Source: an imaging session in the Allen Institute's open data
# A motor cortex neuron surges when water is late, then lets go

For about five minutes, a thirsty mouse received water within a few seconds of each tone. One neuron in its motor cortex controlled the spout, and very little was asked of it. Then the task became much harder. On the first five trials at the hardest setting the neuron burst about three seconds after the tone, just after the moment when water used to come. It stayed active through the longer waits, and earned six rewards in seven trials.

On the following trial, the neuron dropped most of the way back to its resting level. It stayed mostly low for three minutes, and the water all but stopped. Two other cells in the same field had a separate concern: one dimmed and the other brightened when the mouse licked.

This is one session in one mouse. It shows that, over minutes, the output of a rewarded neuron can rise and fall abruptly instead of following a steady course of learning. The animal's expectation and engagement are plausible causes, though neither was measured.

## The circuit and the experiment

The upper layers of motor cortex combine input from sensory cortex, frontal cortex and thalamus, and pass the result to deeper neurons that project to the brainstem and spinal cord. Animals can learn to drive single cells here if reward depends on them. In a closely related task, mice raised the activity of a chosen layer 2/3 neuron over tens of trials, while most surrounding neurons changed little (Daie and colleagues, 2026, bioRxiv preprint).

Here a two-photon microscope followed 27 hand-picked cells, 120 micrometres deep in primary motor cortex, for three minutes of rest and 23 minutes of task. The mouse was a five-month-old female on her fifth day of water restriction, so probably early in training. She carried the gene-editing enzyme Cas9, which marks no cell type. The records name neither the fluorescent indicator nor any edited gene. I treat brightness as a calcium signal, and so as a slow proxy for firing.

After each tone, the brightness of one cell, the conditioned cell, set the speed of a spout that started 7 millimetres from its drinking position. If the spout arrived within ten seconds, a lick released water. The next tone waited at least three seconds, and after a reward it also waited for the cell to fall briefly quiet. The mouse succeeded on 90 of 116 trials.

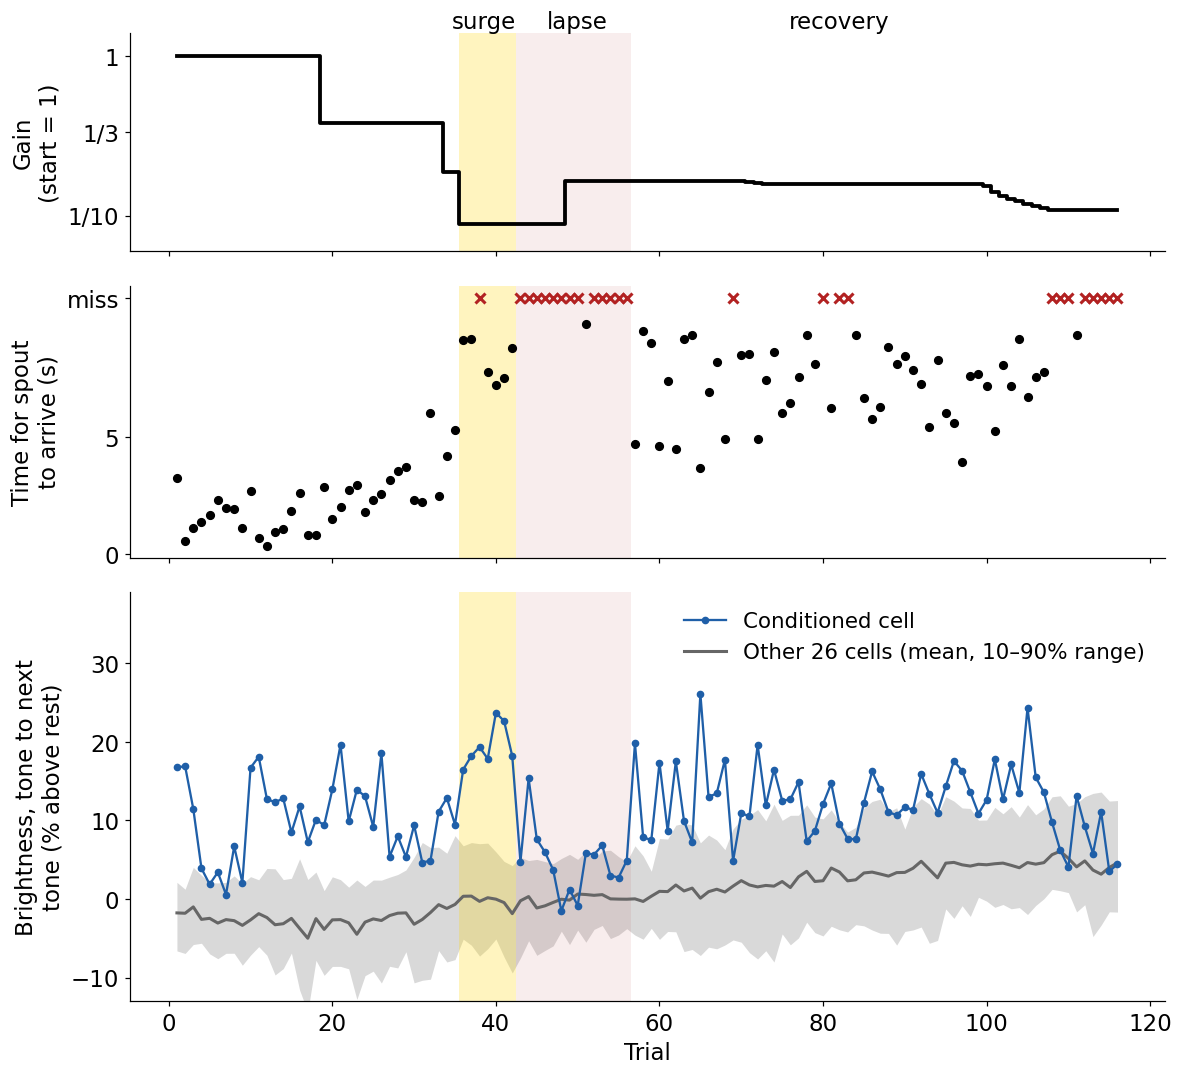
The gain, meaning the spout speed produced by a given brightening, changed several times. It fell to a little over a third of its starting value at trial 19, and to about one eleventh by trial 36. It was eased to one sixth at trial 49, and slid down by another third after trial 100.

The first two settings demanded nothing. Photon noise made the cell's measured brightness flicker, and every upward flicker advanced the spout. A perfectly steady cell with the same noise would have delivered it in 2.6 seconds at the first setting and 6.7 seconds at the second. The real cell was faster, at 1.2 and 2.6 seconds, but the first 33 rewards were assured. Only after the large cut did water depend on the cell rising above rest.

## 1. The conditioned cell bursts largely alone

The conditioned cell produced 112 bursts during the task, counting each brightening of at least 20% above its local baseline. The typical burst reached 27% and lasted 1.6 seconds at half height. Bursts filled about 14% of the time. They came five times a minute during the task and 2.4 times a minute at rest, although that resting figure comes from only seven events.

Most other cells were far quieter. The median cell crossed the same threshold only a few times in the whole task. When the conditioned cell burst, no other cell brightened by more than about 2% on average, and its strongest correlation with any of them was 0.24. A general glow from surrounding axons and dendrites therefore cannot explain the bursts.

Nor does the cell simply move into better focus. Its brightness changed by about 0.5% per micrometre of vertical brain movement, far too little. Bursts were the same size when the brain was near its usual depth as when it was displaced, 27% against 28%. The image did match its reference less well during bursts, so the mouse may often have been moving.

Events this long probably reflect trains of spikes sustained for a second or so. Whatever drives them seems to favour this cell over the others sampled, although weak firing in those would be lost in the noise. It could still be shared with many of the neurons that went unrecorded.

## 2. When water was late, the cell burst just after the time it used to come

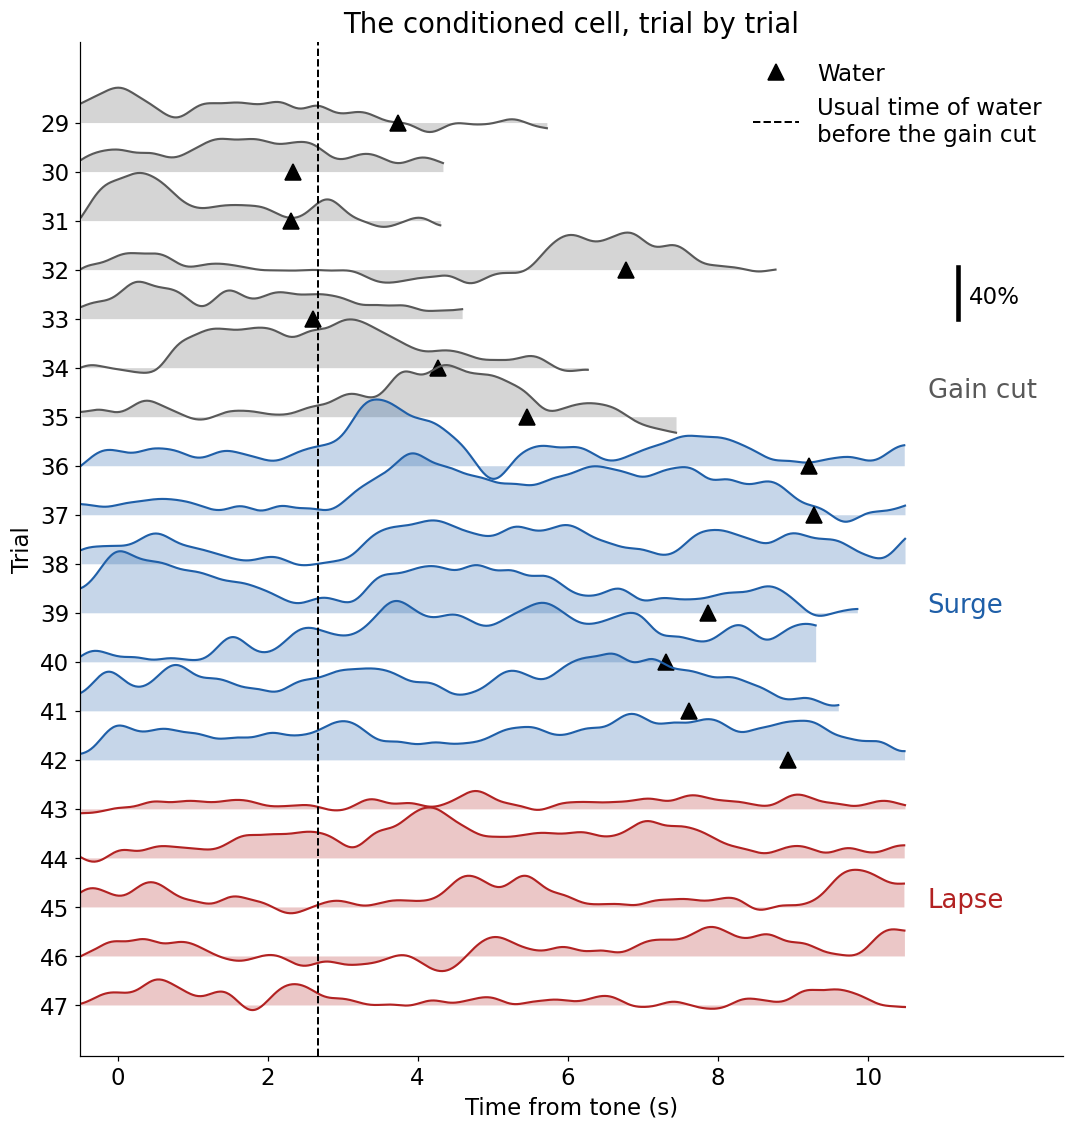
In the 15 trials before the large cut, water came a median of 2.7 seconds after the tone. On the first five trials at the hardest setting, the conditioned cell rose sharply between 3.1 and 3.4 seconds after the tone. The spout had then covered only 1.2 to 3.0 of its 7 millimetres, so its arrival was not the trigger. Such a sharp, shared rise appeared in fewer than one in a thousand random alignments of the same activity. I noticed the pattern after seeing the data, however, so that figure overstates the certainty.

The timed burst was short-lived. It shrank from 35 percentage points to 19 over those five trials, and on the next two the cell was already active and showed no clear rise at that moment. Nor did lateness always provoke it. On trial 32, water took nearly seven seconds and the cell stayed quiet for more than five.

Through all seven trials of this surge, the cell tended to stay active during the wait. Averaged over trials and the pauses between them, it stood 9% above rest at the first setting, 11% at the second and 19% in the surge. About half of that last step has plainer causes. The other cells drifted up by 2.4 points, and waiting, when the cell was already more active, grew from 30% of the time to 68%. Within the waits, the cell went from 15% to 22% above rest, and in their first 2.5 seconds it was no brighter than before. Bursts had already become more frequent after the first gain cut, going from 4.5 to 8.1 a minute, and now came at a similar 9.5.

The extra activity probably mattered. Replayed at the hardest setting, the cell's activity from the opening trials would have succeeded only 10% of the time, and its activity during waits at the second setting about 40%. The surge succeeded on six trials of seven.

The cell subsided as the mouse drank, but water was not the switch. In 26 bouts of licking in which water came more than 0.6 seconds after the first lick, it had already fallen from 21% to 11% above rest before the drop arrived. Water may help to keep it down. Two to three seconds into a bout, it stood 8% above rest if water had come and 16% if it had not, although there were only 15 dry bouts.

My guess is that the cell takes part in an action that the mouse makes when water is overdue, perhaps a reach or a change of posture. Animals commonly respond more vigorously when an expected reward is withheld, and an existing reaction of this kind would explain why the burst appeared at once, without practice. The action was probably not licking, since the five clear bursts came without the sideways shift of the brain that licking causes. The bursts also fell about seven seconds after the previous trial ended, so a timed rebound remains possible, though none appeared in 11 long pauses earlier in the session.

## 3. The cell then fell quiet for three minutes

Trials 39 to 42 were all rewarded. On trial 43, with the gain unchanged, the conditioned cell fell from 18% above rest to 5%. It rallied for one trial, narrowly missed the reward, and then sank again. Over 14 trials, lasting 191 seconds, it averaged 5% above rest and earned a single reward. Its bursts fell to 3.8 a minute and shrank from a typical 30% to 23%. The tongue did not touch the spout for two minutes, though for most of that time the spout was too far away to register an attempt.

The fall belonged to this cell. It lost 14.7 percentage points, while the other 26 changed by +0.2 on average and none lost more than 6.6. Considering only moments when the brain was still and in the same position, the conditioned cell went from about 20% above rest to 5%. Neither fading of the whole image nor a shift of the tissue accounts for that.

Easing the gain did not bring the cell straight back. Seven of the next eight trials still failed, and the cell returned only at trial 57, with one large burst.

A second fall closed the session. As the gain slid down over trials 101 to 107, the cell rose from 13% to 16% above rest, a change within the range of other cells' drift, and all seven trials succeeded. It then fell to 7.5%, again the largest drop in the field, and eight of the last nine trials failed. The lower gain shared the blame, since about half of those nine would have succeeded at the earlier setting. By then the mouse may also have had enough to drink.

Because low activity itself causes failure, the order of events says little about why the cell stayed down. It dropped almost as sharply on four other trials without a lapse following, and it reached its lowest point, the resting level, only after five failures in a row. One reading is that a passing dip became a lapse because the gain was now unforgiving: the water stopped, the mouse stopped working, and the input driving the cell was withdrawn. Fatigue within the cell or its inputs would look similar. Without measurements of the pupil or limbs, the two cannot be separated.

## 4. Recovery rested on a raised floor more than on bursts

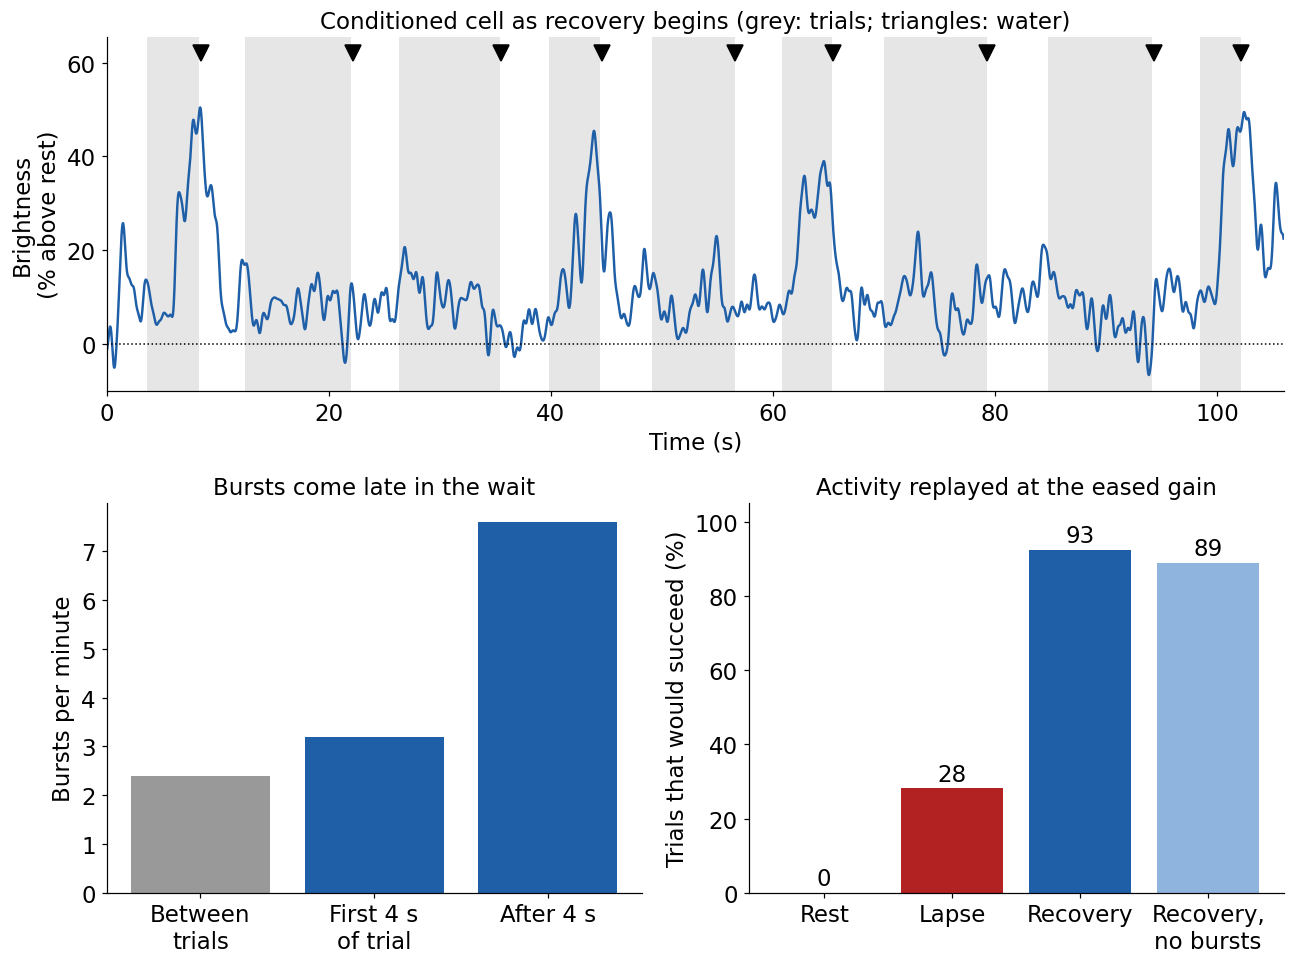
From trial 57 to trial 107 the mouse succeeded on 47 of 51 trials, which looks like a learned skill. The conditioned cell gives a more modest account. It burst 4.2 times a minute, hardly more often than during the lapse. What had changed was its floor. The level that it exceeded nine tenths of the time rose from 4% below the resting mean to 4% above it.

Because the spout accumulated brightness over ten seconds, this small, steady offset went a long way. Replayed at the eased gain, resting activity would almost never have succeeded, and activity from the lapse would have succeeded 28% of the time. Activity from the recovery would have succeeded 93% of the time, and still 89% with the bursts left out. In the real session, 15 of the 19 recovery trials without a burst were rewarded. Bursts mainly saved time, shortening the median successful trial from 8.4 to 6.8 seconds.

The bursts still had a place in the trial. They began 2.4 times a minute between trials, 3.2 times a minute in the first four seconds after the tone, and 7.6 times a minute later in the wait (p = 0.02 for late against early). The tight three-second timing had gone, appearing on only 6 of 51 trials. That would fit an expectation that had moved later as rewards did, or equally a response to the approaching spout. The cell did not get better with practice: time to success showed no trend across these trials (rank correlation −0.05).

The raised floor could be steady low-rate firing in an animal that had re-engaged. It appeared within a few trials, while the rest of the field barely changed. Over the whole recovery, however, part of it could be optical. The other cells brightened by almost 3 points, and three of them rose more than the conditioned cell did. With that shared drift taken out, the replay would have succeeded 81% of the time with bursts and 57% without. The high success rate in this stretch is therefore weak evidence of learning.

## 5. Two cells move in opposite directions around licking

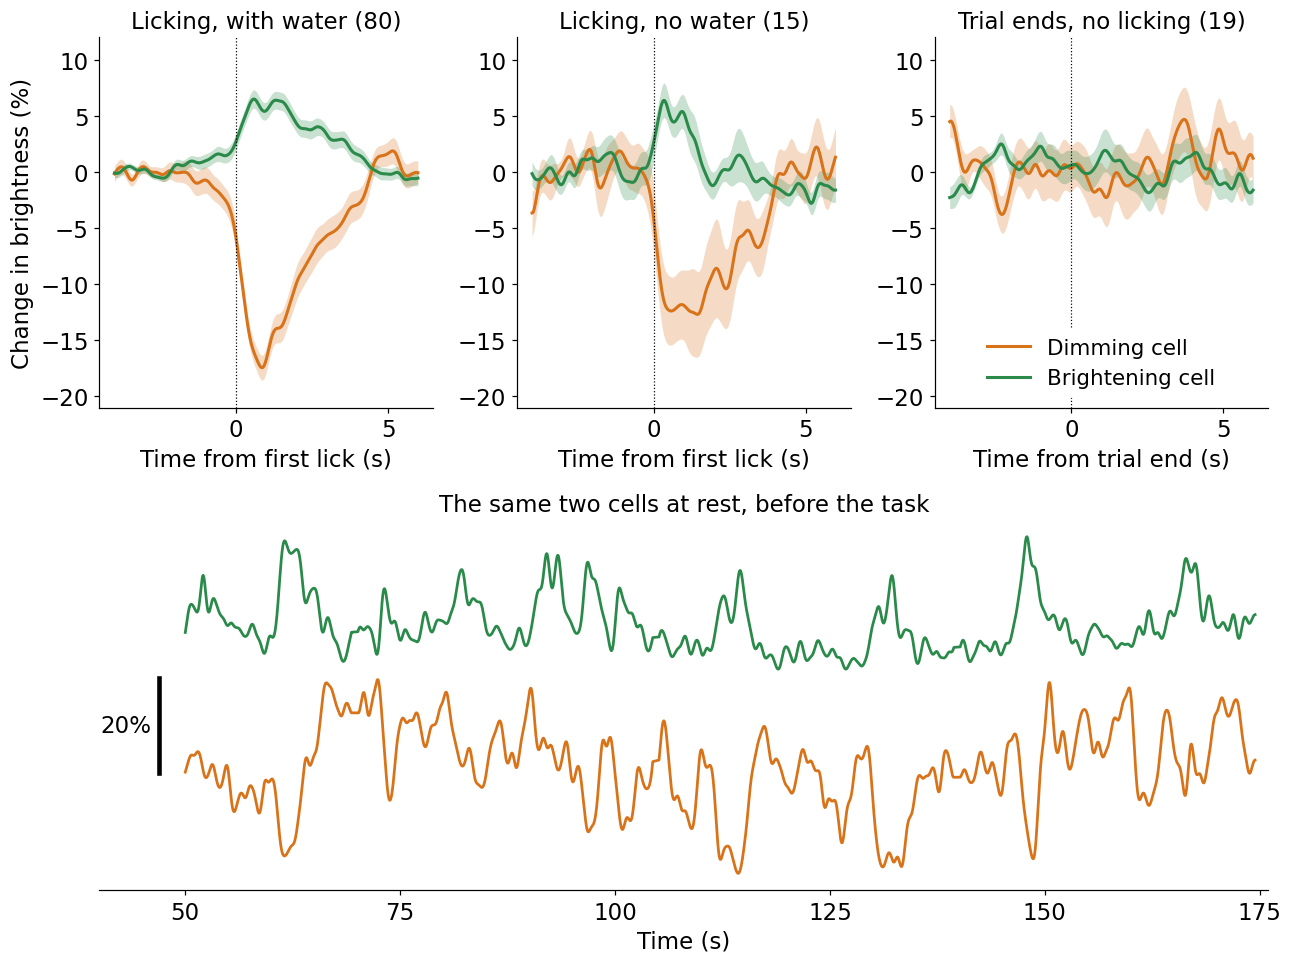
The largest fluctuations in the field belonged to a cell with no control over the spout, and its signal ran downward. It stayed bright while the mouse waited and dimmed when she licked, on 77 of 80 rewarded bouts. The dip averaged 14% over the first second and a half. It was half complete 0.14 seconds after the first lick, deepest at 0.9 seconds, and half recovered by 2 seconds. A second cell brightened by 6% over much the same interval.

Neither cell needed water to respond. During 15 dry bouts, the first dimmed by 12% and the second brightened by 5%. When 19 failed trials ended with no licks at the spout, both changed by less than 1%. The pair thus follows the act of licking, or something that accompanies it.

A calcium signal can only fall this far if it was being held up beforehand. The dimming cell may therefore fire continuously during waiting and pause during movement. Some inhibitory neurons behave in a related way. In mouse whisker cortex, parvalbumin interneurons fire at high spontaneous rates, and fire less on trials in which a stimulus leads to licking (Sachidhanandam and colleagues, 2016, Cell Reports). That this cell is such an interneuron is only a guess.

Licking also moves the brain, and brain movement predicted a third of the dimming cell's variance. Against a purely mechanical account, the dip was still 11% in the ten bouts with the least sideways displacement, and it did not snap back when the microscope corrected for the shift. Blood is a further rival. Changes in vessels can alter two-photon signals as much as activity does (Yogesh and colleagues, 2025, eLife). The quick onset here favours a neural cause, but does not exclude a vessel's shadow.

## 6. The opposition was already there at rest

Before the task began, with no tones or rewards, the same two cells were already alternating. The brightening cell produced 18 events in three minutes, each lasting a little over a second. During 15 of them the dimming cell dipped, by 9% on average across all 18.

Their correlation was −0.49 at rest and −0.43 in the task, in both cases the most negative of all 351 pairs. With the part predictable from brain movement removed, it remained −0.35 and −0.33. It was still −0.30 in task periods when the brain was still and the nearest lick was more than four seconds away. Neither cell led by more than about 0.2 seconds. The conditioned cell was essentially independent of both, with correlations between −0.12 and 0.14.

The wider field kept some of its structure too. The average pair was barely correlated, 0.03 at rest and 0.05 in the task. Yet pairs that went together at rest tended to do so in the task: the two patterns correlated at 0.54, or 0.41 after allowing for brain movement, against no more than 0.28 with cell identities shuffled.

Licking seems to recruit a pattern that the circuit also enters unprompted, perhaps during mouth or face movements, which were not monitored at rest. A common input that excites one cell and inhibits the other would be enough. The timing gives no evidence that either cell acts directly on the other.

## 7. Much of the field's apparent reward response is movement of the tissue

Taken at face value, 24 of the 27 cells responded around reward. Outside the three cells described above, these responses were brief, mostly a few percent in size, and of either sign. They coincided with the brain sliding sideways and moving vertically by a typical peak of about 6 micrometres as the mouse drank, twice as far as at other times. Some changes switched on and off in exact half-second steps, matching the microscope's own position updates, which no neuron would do.

Measured movement predicted 77% of the reward-locked variance in the 24 weaker cells. That may overstate its role, because licking and movement coincide so closely that a real signal driven purely by licks would be predicted about as well. Judged only by its effects away from licking, movement accounted for about half.

Smaller responses survived in 11 to 19 of the 27 cells, depending on how movement was allowed for, and may be real activity or movement too fine to be measured. Movement also predicts much of the reward-locked signal of the conditioned and dimming cells, so the case for those cells rests on their large signals at times when the brain was still. For the rest, the session cannot support a claim of widespread reward coding.

## What the session adds

Two nearly independent signals shared this patch of upper motor cortex. One was an opposition between two cells that existed before the task and was engaged by licking. The other was the activity of the conditioned cell, which tended to burst while water was awaited and subsided as licking began.

When the gain fell fourfold, that cell kept earning water by becoming somewhat more active and staying so through waits three times as long, but it held the effort for only a minute and a half. Its fast rise and fall are easier to explain by changes in the input it received than by gradual strengthening of its synapses. Other work shows that local connections do change with this kind of training (Daie and colleagues, 2026). A burst prompted by an overdue reward, if that is what this was, could give such learning something to reinforce, provided the animal keeps trying.

